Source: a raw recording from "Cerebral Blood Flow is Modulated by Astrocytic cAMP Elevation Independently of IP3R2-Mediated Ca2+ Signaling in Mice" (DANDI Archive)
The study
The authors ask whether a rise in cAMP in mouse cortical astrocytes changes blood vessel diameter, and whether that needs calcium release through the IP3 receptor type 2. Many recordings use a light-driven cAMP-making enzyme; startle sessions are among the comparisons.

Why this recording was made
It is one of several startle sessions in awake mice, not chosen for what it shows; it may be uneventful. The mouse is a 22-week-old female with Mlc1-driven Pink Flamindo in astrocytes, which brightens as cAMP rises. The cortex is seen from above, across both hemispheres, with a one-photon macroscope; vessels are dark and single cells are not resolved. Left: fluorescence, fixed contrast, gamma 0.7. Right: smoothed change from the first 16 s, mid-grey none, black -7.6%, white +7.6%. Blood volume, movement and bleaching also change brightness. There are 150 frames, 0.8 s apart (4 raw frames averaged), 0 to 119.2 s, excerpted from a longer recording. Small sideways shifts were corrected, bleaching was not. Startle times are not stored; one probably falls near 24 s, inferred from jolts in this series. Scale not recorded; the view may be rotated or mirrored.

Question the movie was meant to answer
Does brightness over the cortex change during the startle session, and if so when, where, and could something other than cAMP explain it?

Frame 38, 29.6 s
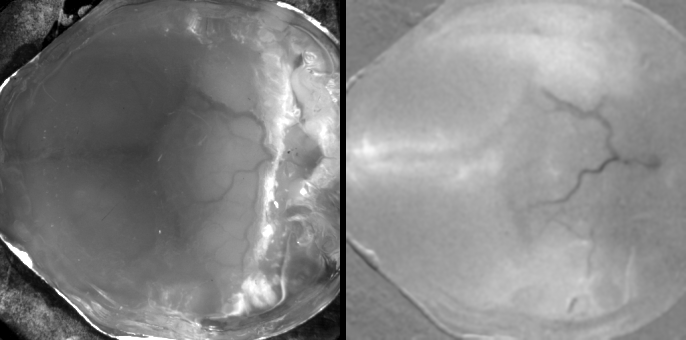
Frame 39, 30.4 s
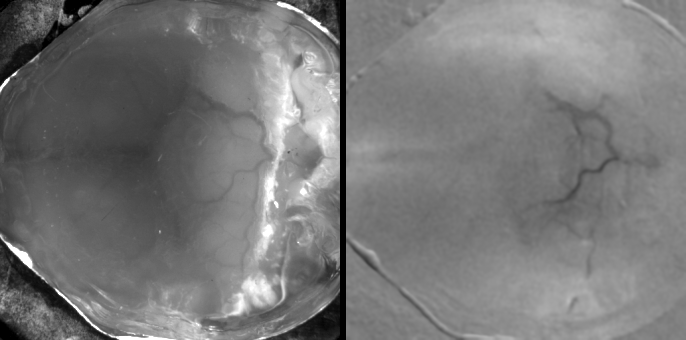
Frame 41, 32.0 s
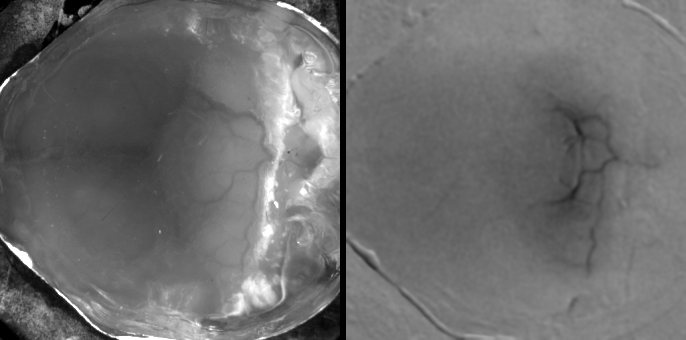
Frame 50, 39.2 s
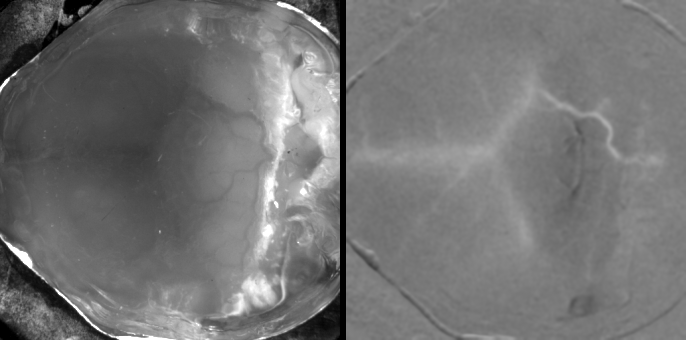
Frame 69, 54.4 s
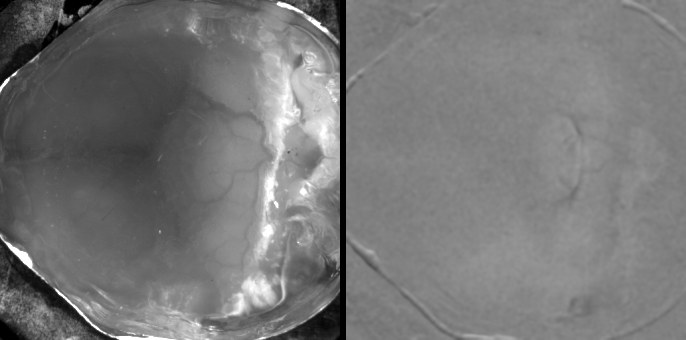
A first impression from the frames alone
Dural sinuses and a surface vein brighten together for about 15 s while tissue only recovers to baseline. Seen: a sharp Y appears at 33.6 s, strengthens to about 38 s, holds to about 42 s and has mostly faded by 54 s. The rim relief hardly changes, so this is not the movement surge. Established: sinuses carry no astrocyte endfeet, and deoxyhaemoglobin absorbs light. Inference: excess flow washed deoxyhaemoglobin out of the veins, so a one-colour cAMP sensor may also carry a venous oxygenation signal. This signal lasts long enough to be mistaken for slow cAMP in tissue near the midline. Venous narrowing would look similar.

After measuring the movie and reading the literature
Brain veins brighten late after a probable startle
In one mouse, about 16 seconds after a probable startle, the large veins over the brain looked brighter for some 12 seconds while neighbouring cortex only returned to normal, which most likely reflects blood absorbing less light and not cAMP, although the cause was not tested directly.

What cannot be settled comes first. The cause needs two-wavelength reflectance, a flow measure and a cAMP-blind fluorophore, and none is in this dataset. The one available test against venous narrowing, vessel width, failed its positive control: a collicular vessel darkened by 26-49% with only about 1-3% change in fitted width.

What is seen is solid. After a probable startle near 24 s the field brightens, then dims. The sagittal sinus, both transverse arms and a curved surface vein then become brighter than before. Midline contrast against its flanks goes from -0.43% at 31 s to +1.57% at 40 s and stays above half for 12-13 s; with strict local rings the three sinus segments peak at 0.59-0.86%, off-vessel lines at no more than 0.18%. Cortex only returns to baseline. A dip separates this from the early surge in 3 of 3 segments.

Could processing make it? Averaging four raw frames (0.8 s) cannot create a 12 s event. It is in the left panel, so smoothing and scaling of the right panel are not needed. Residual shift is flat. The excerpt starts mid-session and the baseline is its first 16 s, so an earlier startle could bias the zero level, but not the rise and fall. Downsizing to 340 px limits width measurement.

Repeats are mixed. Two of four other startle animals show a clear late Y. In other5 it overlaps a second surge, and in other6 only one arm passes, against noisy nulls. In all four the surrounding tissue is also raised, so the clean separation of vein and tissue is a one-animal result.

The likeliest cause is weaker absorption by venous blood: trough depth falls in 9 of 10 sinus segments. Less deoxyhaemoglobin after raised flow is preferred because it follows a darkening of tissue and vessels and because 560 nm light is absorbed more by deoxyhaemoglobin (established). Against it: the lag is long, the other animals lack clear prior darkening, the second surge has no clear late Y, and the loss varies widely between animals. Narrowing remains a serious rival. cAMP is unlikely for the Y itself but not excluded for the broad tissue rise in the other four.

The record already attributes a quick Y to less blood; the source paper could not be opened. The nearest opened paper, PMC11931294, reports early HbT loss in draining and meningeal veins with locomotion; PMC12119086 shows such changes contaminate GFP. What remains new is the late timing in a red cAMP sensor, in 3 of 5 movies: a caution for regions near the midline, and a new case of a known kind.

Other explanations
1. Venous narrowing or less venous blood (about 35%, may be combined with the above). For: draining and meningeal veins lose HbT at locomotion onset (PMC11931294); one segment that shallowed also narrowed (other5, -6.6%). Against: surface vein width rose 3-10%. That is weak evidence: simulation predicts 0 to -15%, about 0 if blur dominates, and a collicular vessel that darkened 26-49% changed width by only about 1-3% at frames 34-42, so width was not shown to be sensitive.
2. cAMP near veins (about 6%). Against: signal follows vessels and main-movie flanks stay at baseline. In four other movies a broad tissue rise coexists and may contain cAMP or blood signals.
3. Movement (under 3%): flat residual offset in the main movie; not measured in the others.
4. Processing (under 2%): see full report.

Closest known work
Nearest opened: PMC11931294 (passages). Locomotion in awake mice gives an early HbT fall in draining and meningeal veins; meningeal veins stayed below baseline over the 5 s analysed. Same: large midline and dural veins absorb less during behaviour. Different: locomotion, multi-wavelength reflectance, 0-5 s; ours is a probable startle, one-colour fluorescence, late phase.
- PMC12119086 (passages): GFP changes from haemodynamic occlusion at locomotion and visual stimuli; suspects the superior sagittal sinus in ACC. Same artefact class.
- PMC6893036 (passages): locomotion raises HbO-HbR and tissue oxygen; no sinus trace in the passages read.
- PMC6981284 (passages): air-puff startle rarely raised astrocytic cAMP in auditory cortex.
- PMC5544736 (abstract only): Pink Flamindo spectrum.
Left as new: only a late venous phase, 8-16 s after the probable startle, in a red cAMP sensor; clear in 3 of 5 movies.

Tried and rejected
- Movement as cause: rejected for the main movie.
- Width as proof against narrowing: attempted, failed its positive control, so not used as proof.
- Equal fractional loss in sinus and vein as support for oxygenation: holds within the main movie (9-15% sinus segments by fit, 15-20% vein) but not across movies; dropped.
- Automatic Y masks: other6 mask included cerebellum, and off-Y nulls reached 0.57 in other2 and 0.43 in other5; replaced by hand lines with local rings and shifted-line nulls.
- Second surge at 84 s as a repeat: not counted.
- Four of four repeats: narrowed to two clear, two partial.

